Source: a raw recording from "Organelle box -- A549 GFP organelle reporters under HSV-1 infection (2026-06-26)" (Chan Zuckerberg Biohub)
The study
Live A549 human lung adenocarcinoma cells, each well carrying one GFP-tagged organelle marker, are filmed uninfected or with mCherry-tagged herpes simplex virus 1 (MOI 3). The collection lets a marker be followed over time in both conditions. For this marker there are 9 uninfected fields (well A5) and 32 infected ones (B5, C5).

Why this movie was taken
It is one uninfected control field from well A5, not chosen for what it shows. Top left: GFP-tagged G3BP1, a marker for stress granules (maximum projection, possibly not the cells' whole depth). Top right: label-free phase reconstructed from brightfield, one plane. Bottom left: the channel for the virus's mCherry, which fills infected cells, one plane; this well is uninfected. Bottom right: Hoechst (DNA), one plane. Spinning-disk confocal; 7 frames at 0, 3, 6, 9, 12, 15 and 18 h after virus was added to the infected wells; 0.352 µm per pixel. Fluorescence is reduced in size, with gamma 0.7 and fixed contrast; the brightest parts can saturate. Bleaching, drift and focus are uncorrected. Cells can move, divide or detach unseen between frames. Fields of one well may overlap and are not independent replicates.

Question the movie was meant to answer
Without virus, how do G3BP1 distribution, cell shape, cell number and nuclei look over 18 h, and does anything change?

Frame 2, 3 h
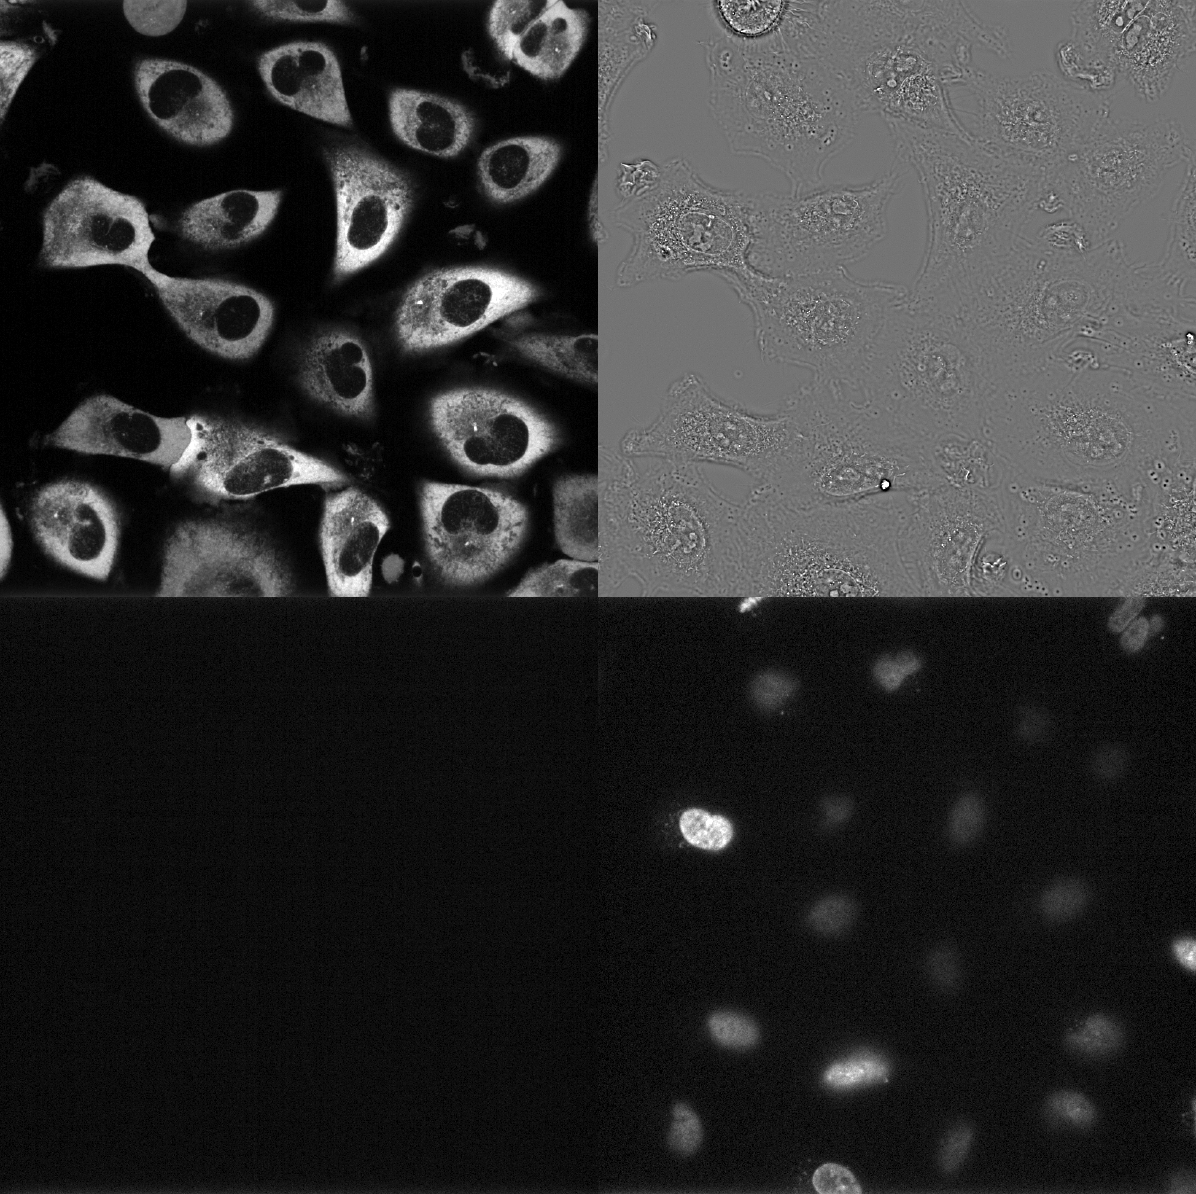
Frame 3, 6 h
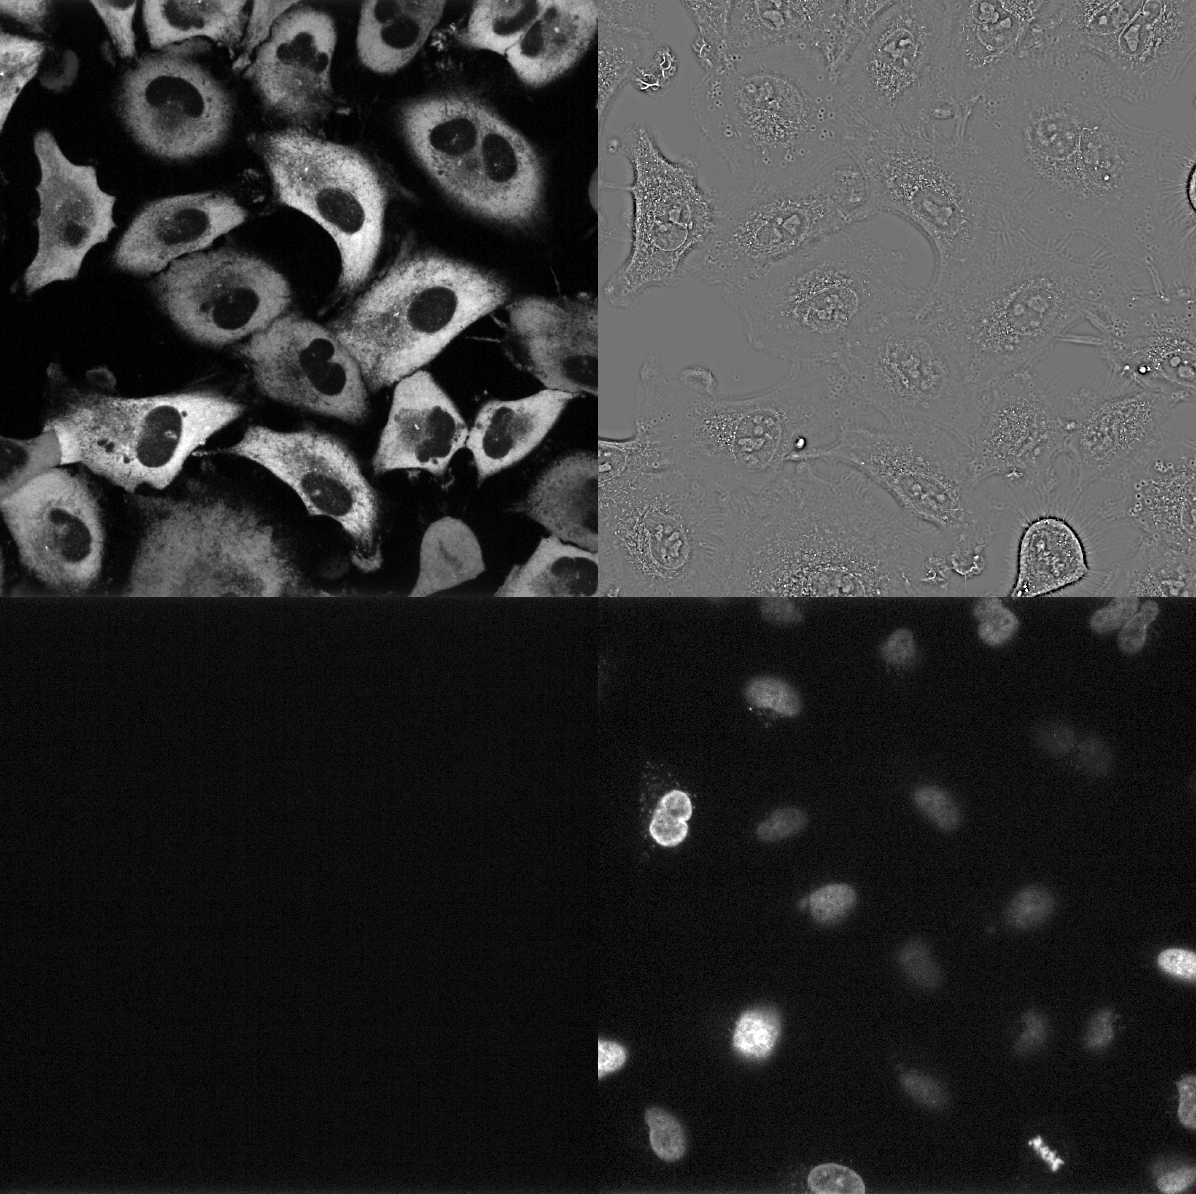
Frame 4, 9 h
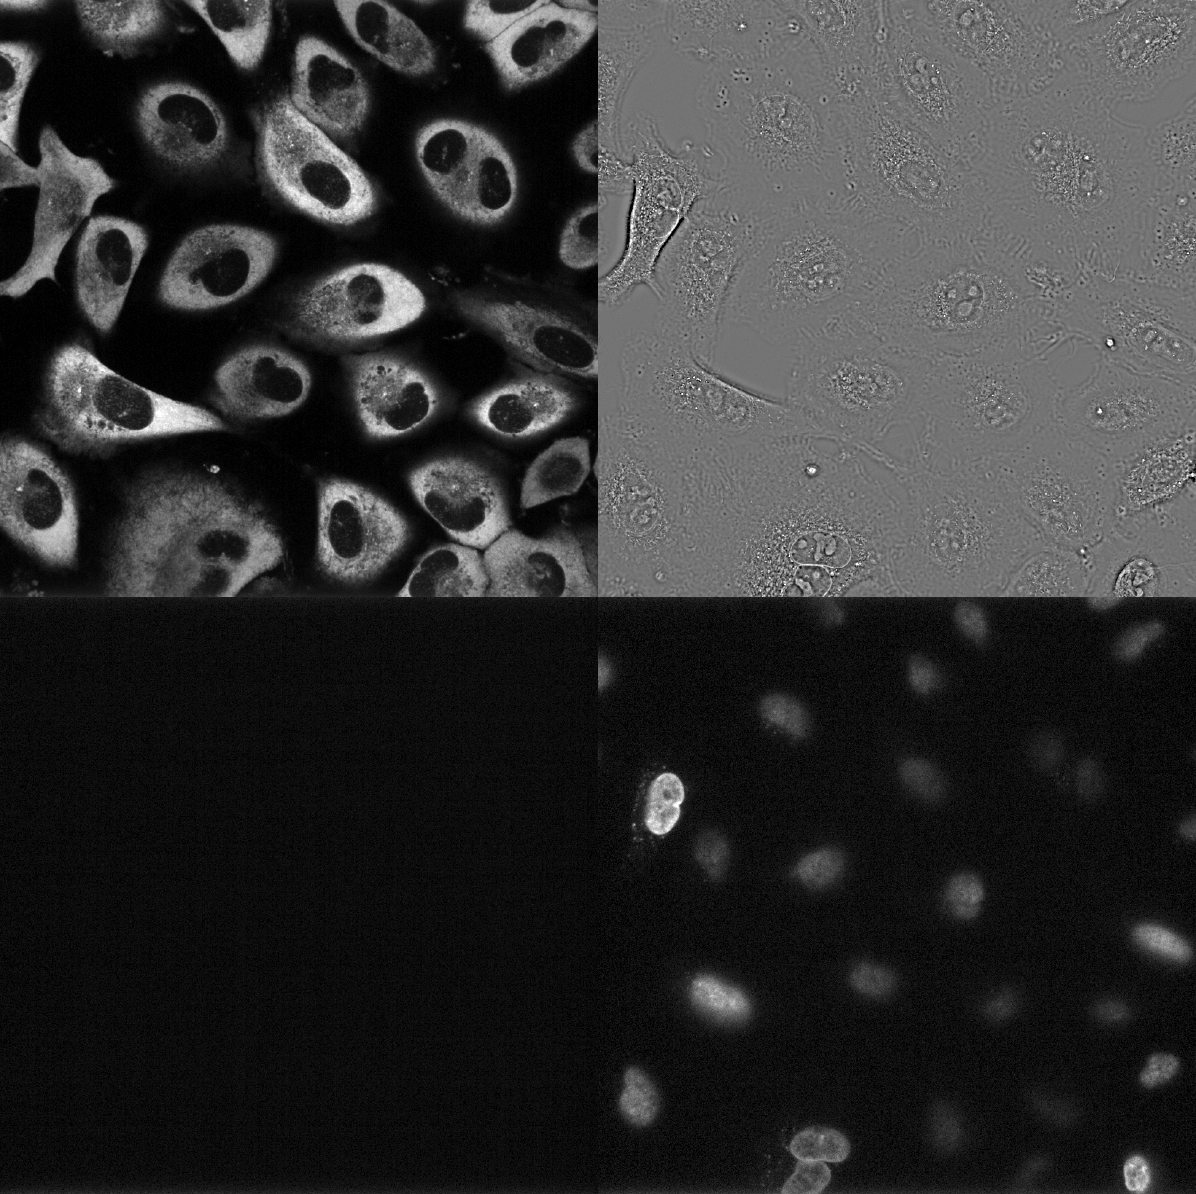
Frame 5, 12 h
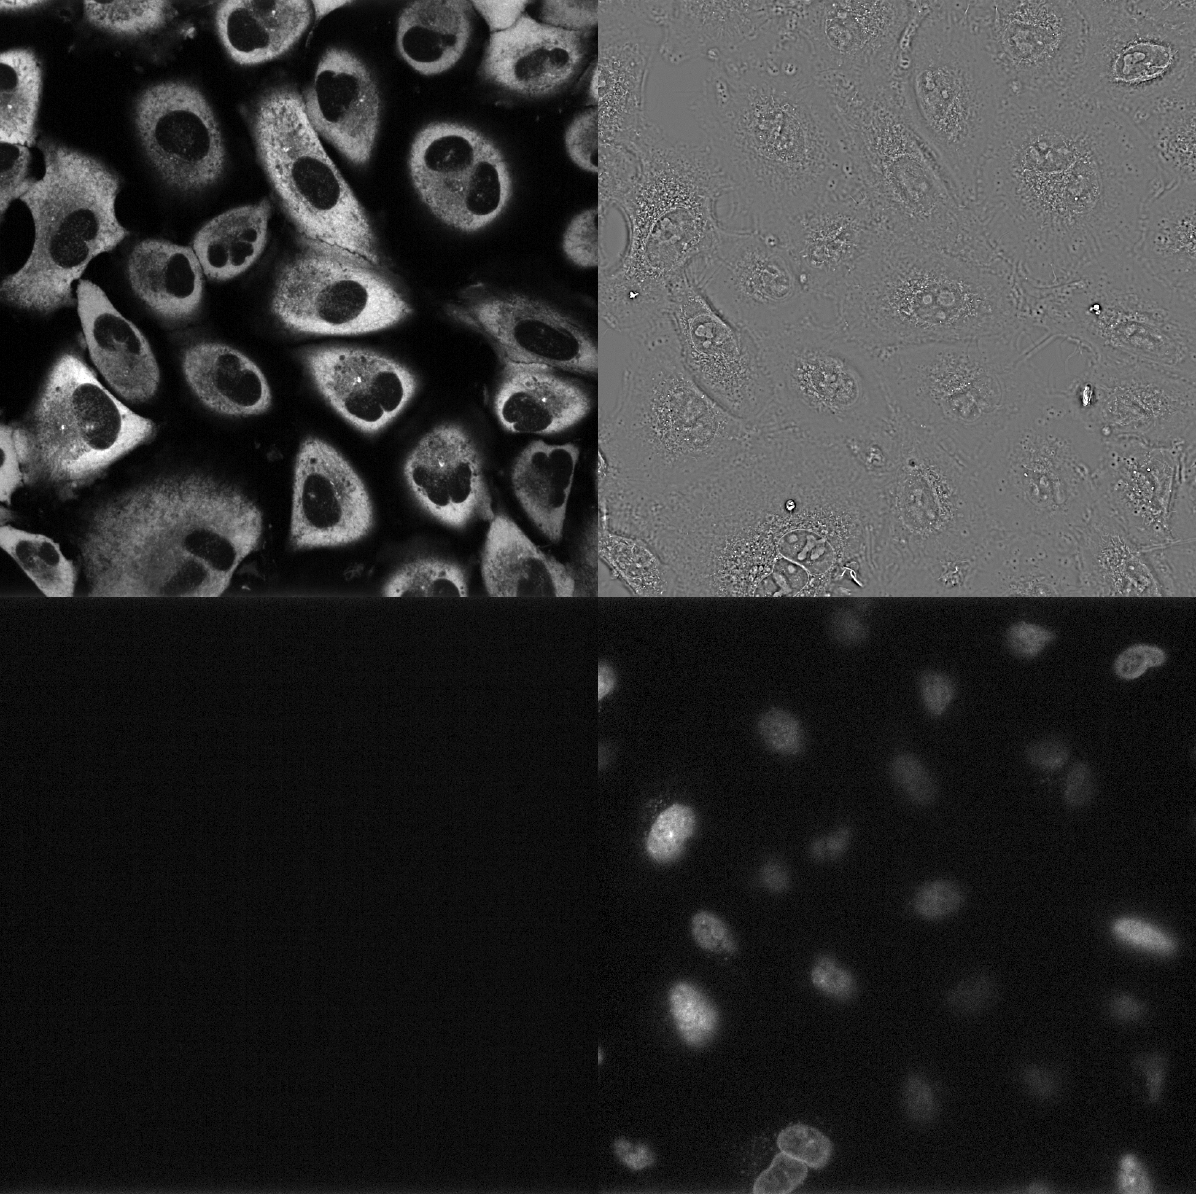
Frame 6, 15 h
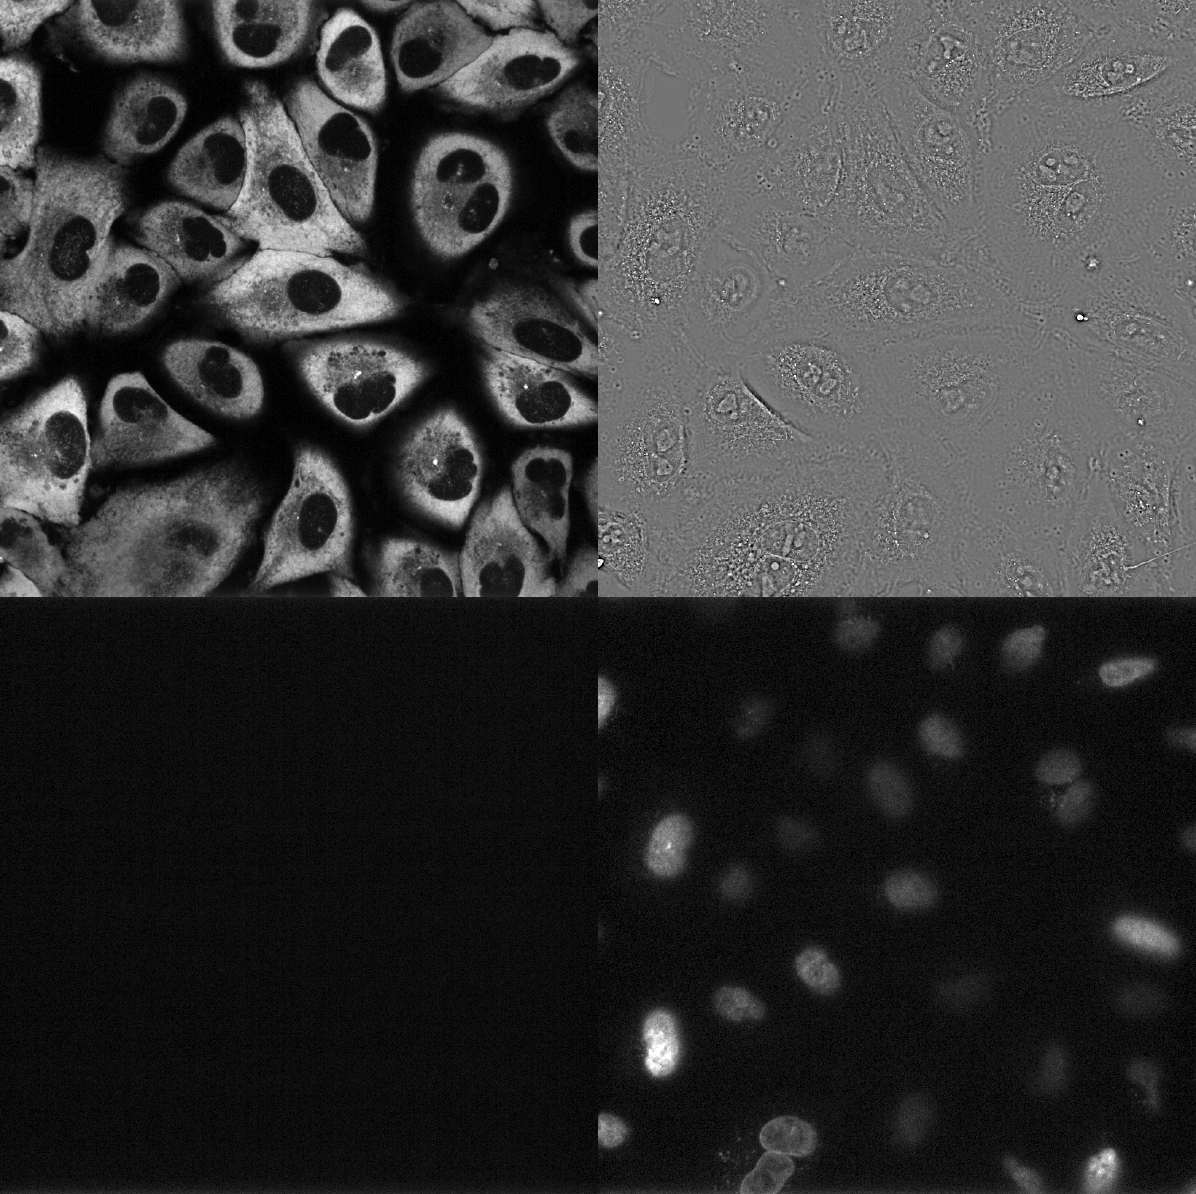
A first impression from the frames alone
A presumed daughter pair re-forms one outline with two nuclei and stays undivided for at least 12 h. Frames: one bilobed nucleus at 0 h, two separate G3BP1 outlines at 3 h, then one smooth outline holding two nuclei from 6 to 18 h. The nuclei drift apart slightly without any visible division, while neighbours divide. Inference: late cytokinesis failure with furrow or bridge regression, or fusion of neighbours. If real, this is spontaneous tetraploidisation caught in an unstressed control. The 3 h gaps leave cell identity unproven.

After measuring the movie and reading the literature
Newly divided cell pair merges into one binucleate cell
In an uninfected well, one lung cancer cell appears to have become two by 3 h, but by 6 h these lay inside one outline with two nuclei and stayed that way to 18 h, which is best read, in this single unlabelled case, as a cell division that failed at its last step.

The tests that would settle this, a membrane or bridge label and frames every few minutes, cannot be run here, and my substitute, a measure of the GFP border, failed: it misses known borders. What follows is one event.

The first reader's sequence is real. A single A549 cell with a lobed nucleus at 0 h is replaced at 3 h by two bodies whose summed area equals that of the first (892 against 894 µm2), with nuclei about 31 µm apart. From 6 to 18 h one convex body with two nuclei of similar size lies at the same place, in 5 of 5 frames. The nuclear midpoint moves about 1.5 µm between 3 and 6 h and no other pair is near. One detail is wrong: the nuclei do not keep drifting apart (17.6 µm at 6 h, 21.1 at 9 h, 15.9 at 18 h).

At 3 h phase shows a double bead between the bodies that resembles a midbody, the plug of the bridge joining sisters. I first took it as strong support. A fairer count finds 3-5 similar bright spots per 1000 µm2 of dim ground, so it may be chance. A like bead is visible in only one of four other sister pairs.

The best account is failure of the last step of division, with the bridge regressing between 3 and 6 h, about 70%. Mitosis, bridge, regression and tetraploidy are all inferred; Hoechst follows focus too closely to test DNA content.

The main rival is two sisters pressed together, about 18%. In A_5_6 one pair looks like one cell at 15 h and is divided again at 18 h, and a maximum projection can blend overlapping cells. A bright phase line also runs between the target's nuclei, though it follows the nuclear edges and stops short of the cell edge. The 3 h spacing, not editing, hides the division. Projection of limited depth could also exaggerate the gap at 3 h and probably explains the GFP jump at 6 h.

Of five presumed sister pairs followed, this is the only one that stayed merged; the other four ended as two cells. That gives no rate. Three other uninfected fields show no clear repeat.

Nothing here is new in kind. About 10% of control mitoses failed cytokinesis in a five-line study including A549 (PMC7565962), and late regression is filmed in detail in human hepatocyte organoids (PMC11090133). Its use is as a caution: a binucleate cell in an infected well need not come from viral fusion.

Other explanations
1. Closely apposed sisters whose border is not resolved, about 18%. For: one A_5_6 pair looks merged at 15 h and is divided again at 18 h; midline black top-hat is 0.033-0.045 in the target against 0.035-0.104 in A_5_6 sister pairs and 0.022-0.028 in another apposed pair at two frames, so a negative is weak; bright phase line between the nuclei. A maximum projection can also blend overlapping cells. Against: the line follows the nuclear edges and stops short of the cell edge; no border in 5 of 5 frames; convex contour.
2. Fusion of sisters that had fully parted, about 7%. For: separate cell bodies at 3 h. Against: regression of a bridge needs no fusion step; continuity at 3 h is not excluded.
3. Fusion of unrelated neighbours or mistaken identity, about 3%. Against: position matches to about 1.5 µm, no other candidates.
4. A lobed or binucleate cell pulling apart transiently without mitosis, about 2%. For: lobed nucleus at 0 h, and mitosis was not filmed. Against: lobed nuclei are common in dividing and non-dividing cells here.
Splicing, display scaling or saturation: unlikely, since the channels agree and neighbours move continuously.

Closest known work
Nearest: PMC7565962 (opened in passages). Five lines including A549/FUCCI filmed every 6 min; about 10% of control mitoses failed cytokinesis against 50-80% after YB-1 loss. Same: cell line, failure in control cultures. Differs: controls were siRNA-transfected, the text gives a pooled figure and I did not see the figure; regression after separation is not its focus. Left as new: nothing of substance, only one more instance with a G3BP1 label.
PMC11090133 (opened in passages): human hepatocyte organoids become binucleate when the membrane leaves the midbody and regresses; 5-8% of M phases. Same: late regression. Differs: physiological liver endomitosis, dense labelled imaging.
PMC6702736 (opened in passages): BJ fibroblasts held in suspension; some become binucleate by furrow regression after re-adhesion. Differs: detachment as trigger.
PMC5438690 (opened in passages): failed cytokinesis gives binucleate tumour cells in spheroids, less in 2D.
PMC5355243, PMC4910772 (abstracts only): binucleate cells after fibre exposure.

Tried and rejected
Bead rarity as proof of a midbody: withdrawn. The first detector was tuned to the bead and missed the control bead; a looser one shows that such peaks are common. Integrated Hoechst for ploidy: focus dominates. GFP border measure: misses known borders (first version crashed). GFP mass: spoiled at 6 h. Image-shift check crashed and was replaced by following neighbours by eye. Bright phase spot at (508,178) at 6 h as a midbody remnant: cannot be told from debris.

